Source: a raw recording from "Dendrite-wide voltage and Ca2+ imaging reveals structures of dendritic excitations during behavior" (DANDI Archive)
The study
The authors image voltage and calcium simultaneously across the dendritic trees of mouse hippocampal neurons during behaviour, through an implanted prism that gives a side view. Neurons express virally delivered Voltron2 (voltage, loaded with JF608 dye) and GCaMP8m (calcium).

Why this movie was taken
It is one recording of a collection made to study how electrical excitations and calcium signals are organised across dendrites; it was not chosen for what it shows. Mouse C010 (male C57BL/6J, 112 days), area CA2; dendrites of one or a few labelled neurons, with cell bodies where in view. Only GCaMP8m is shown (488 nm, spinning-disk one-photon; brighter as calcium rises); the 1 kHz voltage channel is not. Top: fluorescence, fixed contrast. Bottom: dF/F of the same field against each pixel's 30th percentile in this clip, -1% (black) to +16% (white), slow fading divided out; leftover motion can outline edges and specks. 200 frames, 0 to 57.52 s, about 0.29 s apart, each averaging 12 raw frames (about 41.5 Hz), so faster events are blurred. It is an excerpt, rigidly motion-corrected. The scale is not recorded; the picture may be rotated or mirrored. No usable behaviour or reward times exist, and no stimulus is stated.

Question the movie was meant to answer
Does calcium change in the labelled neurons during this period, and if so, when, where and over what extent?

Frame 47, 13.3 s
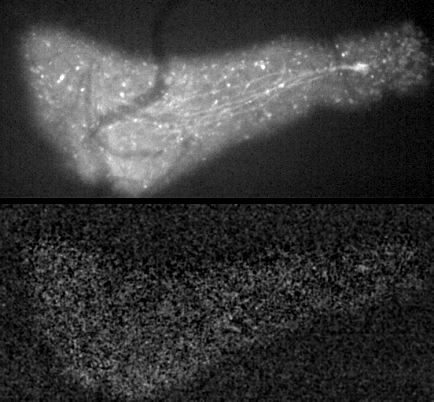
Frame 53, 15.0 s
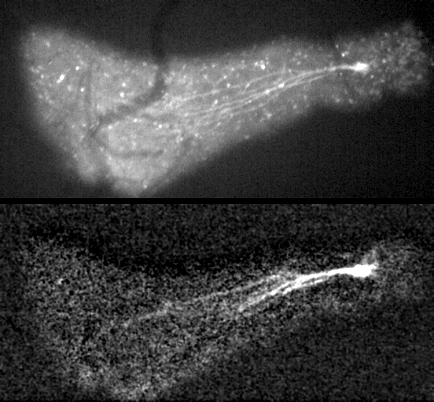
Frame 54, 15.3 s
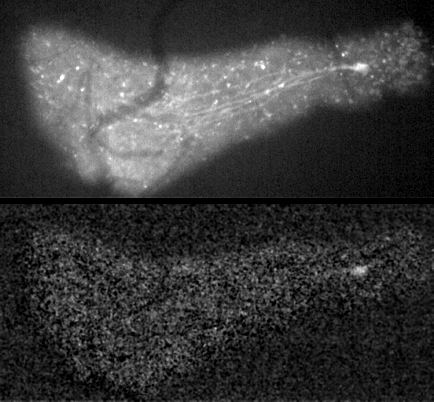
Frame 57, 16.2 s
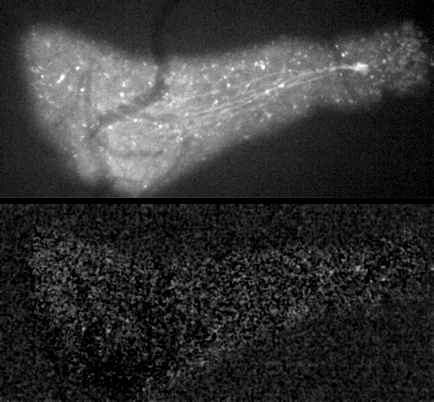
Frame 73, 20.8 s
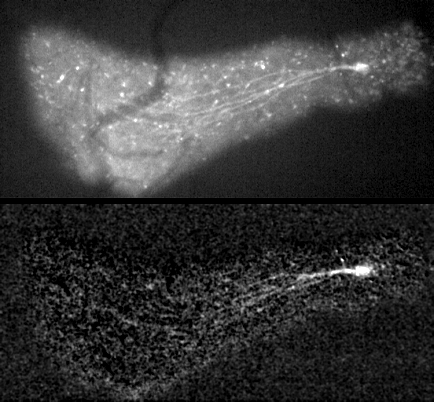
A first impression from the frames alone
A process near the vessel is active just before the neuron's first burst and seems absent from the arbor revealed at 57.5 s. Seen: at 14.7 s the vessel-side streak and a blurred patch on the same line nearer the soma are lit while the soma barely is. At 15.0 s a thin line joins them. The 57.5 s frame can serve as a map of the neuron's branches: its uppermost daughter overlaps the somatic part of this line, but turns away at the vessel, while the 14.7 to 15.0 s streak runs straight on at a different angle. Inference: at least the vessel-side part probably belongs to another labelled cell or axon active just before the burst, possibly as shared input. A distal branch of this neuron firing first would be more remarkable but now looks less likely.

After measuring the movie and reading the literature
Another cell's fibre probably flickers before a burst
A thin fibre beside a blood vessel brightened just before 1 of 5 calcium events in a nearby neuron; it probably belongs to a different labelled cell, and the timing may well be chance.

What could not be tested comes first: whether the fibre is physically connected to this neuron. That needs a structural stack, or the 1 kHz voltage and 41.5 Hz calcium data. Identity below is inference.

The observation holds. A thin fibre beside the vessel has its two brightest frames of the clip at 52 and 53, z 6.3 and 5.2. The cell body is at baseline in frame 52 and up 10.9% in frame 53. Had it risen with the fibre, frame 52 should have shown about 13%. The lead is therefore real, somewhere between just above zero and 0.58 s; averaging 12 raw frames hides the rest.

Could processing have made it? Averaging blurs timing but does not create a lead of this form. Frames are registered to under 0.1 pixel and no dark flank accompanies the fibre, though axial or non-rigid motion along a vessel is not excluded. The excerpt limits us to five soma events, and the largest, which serves as the map, is cut off at its end.

Whose fibre? In the map the upper daughter dendrite follows the line to the vessel, then turns away. On the fibre's axis at x = 171 to 179 the map reads 2.3%, against 14 to 22% on that daughter and its up-turn. Farther out the tree crosses the fibre and absence cannot be judged. The line joining patch and fibre in frame 53 is the neuron's own daughter at ordinary strength. The fibre also lights weakly without the soma in frame 77, and another fibre foreign to the tree lights in frame 64. Four of five other movies hold separately active labelled cells.

The patch is less clear. It follows the fibre outside the events (r 0.295; 0.43 with motion and background removed; no shift as high). Against this, 2 of 141 displaced segments do as well, one quarter of the clip shows r 0.00, and the patch also follows the upper daughter (r 0.31). It may mix two sources.

Another labelled cell is thus the best reading, about 80%; an uninvaded branch of this neuron keeps about 12%. No second cell body is seen.

The lead occurs before 1 of 5 soma events. Random placement gives 2.5 to 7%, for a case chosen afterwards, so shared input is not supported. Contamination by other labelled processes is a stated caution in PMC6974354; dendrite-first spikes are known in CA2 slices (PMC4270080) and in CA3 in vivo (PMC13475495). The source preprint was not found. What is left is one instance of a known hazard.

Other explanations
1. Distal branch of the same neuron active first, about 12%. For: CA2 dendritic spikes precede somatic firing in slices (PMC4270080); frame 53 looks continuous; the patch follows the upper daughter. Against: the gap at x = 171 to 179 in frame 200; silence before the events at frames 60, 73 and 149 (z 0.3, -1.2, 0.1). It survives if back-propagation skipped this branch or it joins the arbor where they cross.
2. Vessel-edge or axial-motion artefact, about 6%. For: the streak runs along the vessel's lower edge. Against: shifts under 0.1 px, no paired dark flank, and patch co-variation that survives regressing out shifts and background. Non-rigid or axial motion was not tested.
3. Shared or presynaptic input, about 10%, overlapping with the main reading. For: it leads. Against: 1 of 5 soma events; 1 to 3 randomly placed streak events fall just before one of five onsets with probability 2.5 to 7%, and this case was picked after the fact.
4. Noise, about 1 to 2%.

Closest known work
Nearest: PMC6974354 (passages opened), V1 layer 5. Same: it states that axons or dendrites of other labelled neurons can produce apparently local signals in single dendrites, even with sparse labelling, and it excluded overlapping regions. Differs: cortex, two-photon; no lead before a burst in what was read.
PMC13475495 (passages opened), CA3 in vivo. Same: dendrite-initiated events with strong distal and weak somatic signal; a figure marks another cell's dendrite with independent activity. Differs: CA3, dendrites assigned to their cell, 64 events from nine cells.
PMC4270080 (passages opened), CA2 slices. Same: dendritic spikes precede somatic spikes. Differs: evoked and electrical.
PMC5823956, FISSA (not opened; abstract seen): out-of-focus light from other cells contaminates regions of interest.
Left as new: only this one instance in a CA2 prism recording.

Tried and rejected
Vessel-edge motion: no dark flank, shifts under 0.1 px. Frame 64 as a repeat: a differently placed fibre. Frame 53's joining line as proof of continuity: it lies on the upper daughter at ordinary strength. Repeated lead before other soma events: not found. A streak at 36.1 s (frames 126-127): nothing on the segment. Second gap near x = 137: dropped, the streak is not clear there in frame 52. My first draft said that the upper daughter does not follow the patch: corrected, r 0.31. An unsupported paper id in the first draft was removed.

